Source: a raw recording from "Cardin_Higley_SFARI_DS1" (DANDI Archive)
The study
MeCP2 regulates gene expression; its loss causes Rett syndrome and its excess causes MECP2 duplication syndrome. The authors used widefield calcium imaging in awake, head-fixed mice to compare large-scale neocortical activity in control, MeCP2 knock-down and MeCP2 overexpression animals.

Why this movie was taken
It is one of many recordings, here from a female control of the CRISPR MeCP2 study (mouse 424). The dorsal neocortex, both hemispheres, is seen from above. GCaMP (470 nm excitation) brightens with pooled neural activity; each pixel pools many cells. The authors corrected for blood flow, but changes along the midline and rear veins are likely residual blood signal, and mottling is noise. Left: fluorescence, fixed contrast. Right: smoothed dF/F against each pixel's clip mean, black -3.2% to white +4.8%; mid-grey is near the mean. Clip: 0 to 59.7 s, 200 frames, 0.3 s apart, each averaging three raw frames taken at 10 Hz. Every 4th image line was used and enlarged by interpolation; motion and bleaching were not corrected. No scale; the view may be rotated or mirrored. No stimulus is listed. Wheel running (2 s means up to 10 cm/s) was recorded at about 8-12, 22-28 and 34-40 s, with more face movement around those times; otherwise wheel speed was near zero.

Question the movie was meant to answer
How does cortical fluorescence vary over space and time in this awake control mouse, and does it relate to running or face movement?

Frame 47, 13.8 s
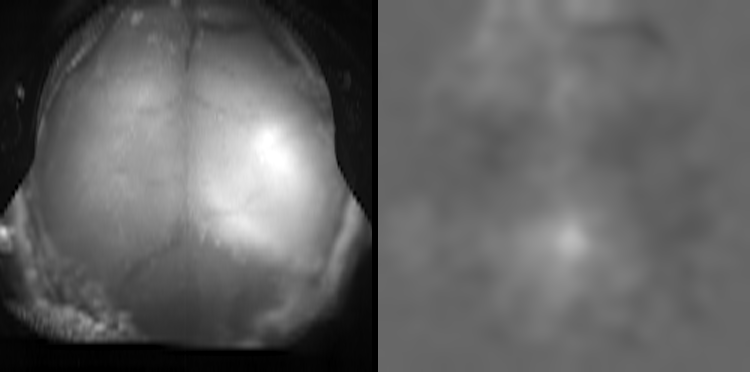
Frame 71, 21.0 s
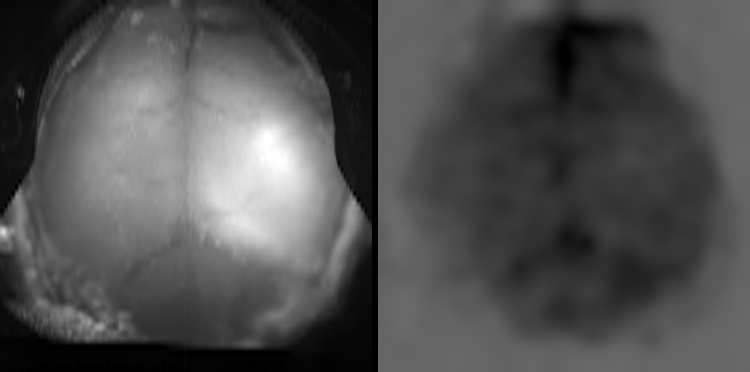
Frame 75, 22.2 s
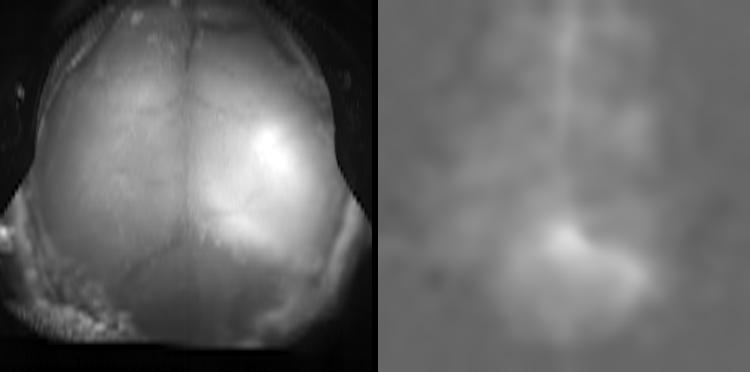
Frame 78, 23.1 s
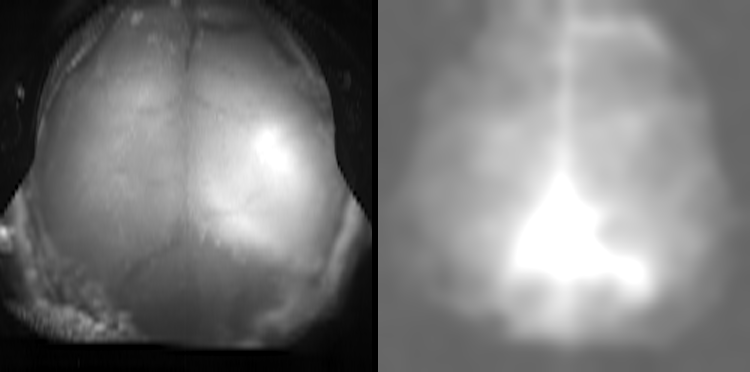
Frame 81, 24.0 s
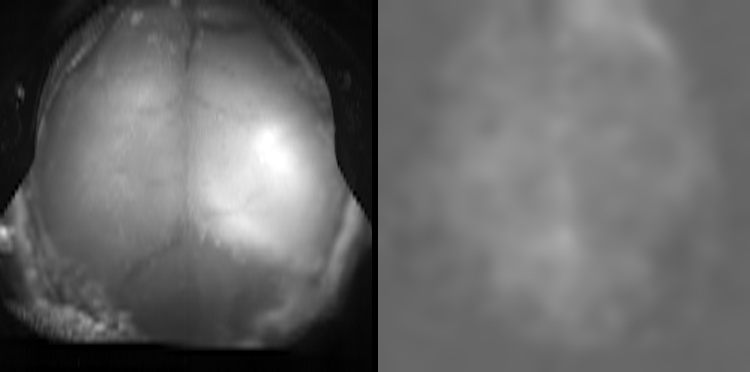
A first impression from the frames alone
Running peaks and resting troughs share nearly the same midline-centred shape with opposite sign. Seen: the first-bout peak (10.2 s) saturates a medial wedge that widens toward the rear. The deepest rest trough (42.0 s) saturates dark in almost the same wedge. The second-bout peak (23.1 s) and the trough at 47.7 s likewise share a rear triangle with a hook along one venous branch. The notes call the peaks largely neural and the troughs largely vascular, but a shared map suggests one process moving both ways. Inference: candidates are blood content of the dural sinuses and nearby cortex, over- or under-subtraction in the blood correction, or brain pressure or height changing with posture and body-muscle tension. A medial cortical activity mode lying over the sinus remains possible. If the shared mode is not neural, the largest running 'activations' are overestimated. Clipping at both display limits exaggerates the resemblance.

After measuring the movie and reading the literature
Running peaks and resting troughs share vein-centred shape
In this one-minute brain recording, brightening while the mouse ran and dimming while it rested followed similar maps strongest over large surface veins, which suggests but does not prove that blood changes contribute to both.

Not tested first: whether blood or neurons drive the pattern. That needs a reference channel, GFP-only mice or reflectance, none of which is in this dataset sample.

Seen: the first reader was right that running peaks and resting troughs resemble each other with opposite sign, and that clipping is not the cause. I rebuilt unclipped dF/F from the left panel (r=0.999 with unclipped right-panel pixels). The named pairs correlate at -0.92 and -0.90, or -0.91 and -0.67 with midline, rear and vessels masked. But referencing every frame to the clip mean partly forces highs and lows to mirror each other. Using local changes over at most 1.8 s instead, 39 of 44 pairs of run rises and rest falls still had r below -0.5, with median -0.65; masked, 35 of 44. These pairs come from 4 rises and 11 falls in one mouse. Much of the masked agreement is a smooth medial-to-lateral gradient. The maps are similar, not identical, and confluence peaks are nearly twice its troughs.

In other movies, the mean rise and fall maps with veins included are reversed in 4 of 4 testable (mean-map r -0.80 to -0.94). Outside veins this remains clear only in the second movie of mouse 424; in mice 103, 112 and 105 only 2/30, 0/12 and 5/36 pairs pass. Mouse 20030 could not be tested. So I claim a vein-centred mode in four mice, and a shared cortical shape only in mouse 424.

Inferred: the vein part is probably blood volume (about 0.6). Relative change is greatest on the confluence, midline and a rear branch. Its sign fits venous haemoglobin loss at locomotion and dural constriction; GFP mice show locomotion signals too. Against this, the confluence's raw-count change exceeds its mean flank in only 19 of 32 extreme frames, vein and cortex show no lag, and fast fluctuations have the same map. Pial dilation would darken cortex, whereas cortex brightens here, favouring a neural share. Lateral cortex follows wheel speed (r=0.65, 0 of 29 circular shifts as high). Lateral motion is negligible; axial motion is untested.

After subtracting the scaled trough map, about 1% of peak energy remains, including two symmetric limb-like spots of 0.4-0.5%. This does not mean that 99% is vascular, because troughs may also be neural.

No source paper was found, and the record already warns of residual blood signal. The nearest opened paper is PMC11931294. What remains is an ordinary, useful caution: running maps in this mouse should not be read as purely neural until the reference channel is checked.

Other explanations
1. Neural global/medial arousal mode: about 0.25 as the main cause overall, and not excluded at all for cortex. For: zero lag, persists outside vessels in mouse 424, lateral cortex vs wheel speed r=0.65 (30 bins of 2 s; 0 of 29 circular shifts as high; detrended 0.68), limb-like bilateral residual. Against: maximal on veins; rest-only face correlation -0.04 in 23 bins; outside-vessel reversal largely fails in the other 3 mice tested.
2. Brain height, pressure or focus: about 0.1. Texture gain vs signal r=-0.58, though gain SD is only 0.003. Untested axially.
3. Lateral motion: under 0.05; range under 0.03 displayed px, correlations 0.29 and -0.47.
4. Over- or under-correction for blood: a form of the best explanation; direction undecidable.
5. Projection/averaging/reference: clipping rejected as the cause; mean-referencing inflates agreement but does not create it (39 of 44 local pairs). The 7 px smoothing and vessel spread may carry vein signal past the mask. Three-frame averaging at 10 Hz can alias breathing and pulse into the fast band.
6. Slow drift: confluence -5.2%, lateral -1.5% over the clip, deepening late troughs; short local differences largely remove it.

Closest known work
Nearest: PMC11931294 (opened, passages read): locomotion causes early HbT decrease in veins draining to the sagittal sinus and in meningeal veins; draining veins later rise above baseline. Same: running, large veins, implied brightening. Differs: reflectance spectroscopy over whisker cortex, no GCaMP, no comparison of run-peak with rest-trough maps. What is left as new is only that single-mouse-level map comparison.
PMC12119086 (opened, passages): GFP signals change with locomotion in widefield and two-photon, attributed to occlusion; sinus thought to contribute in ACC.
PMC4922613 (opened, passages): large global haemodynamic component in visual cortex tracking pupil.
PMC4181491 (opened, abstract is the whole text): most dural vessels constrict in running; all pial vessels dilate (which would darken cortex, the opposite of the running peaks seen here in cortex).
PMC11209646 (opened, passages): arousal coupling of voltage and blood signals differs by region; favours the neural rival for medial sensory cortex.

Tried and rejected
Went against or limited the reading: raw-count excess at the confluence in only 19 of 32 extreme frames over mean flank and 12 of 32 over both (my first draft cited only the two most favourable frames); outside-vessel reversal 0/12, 2/30 and 5/36 pairs in mice 112, 103, 105; gradient-removed correlations -0.45 and -0.19; no lag; same map in the fast band; sinus residual vs speed 0.16 and rest-only face -0.04. Run-minus-rest mean maps vs rest PC1 are inconsistent: main 0.97, 112 0.98, 424b -0.12, 103 0.34, 105 -0.66. The event scripts gave 4 or 3 run rises, depending on trace and threshold. One registration attempt failed on a library version and was replaced.

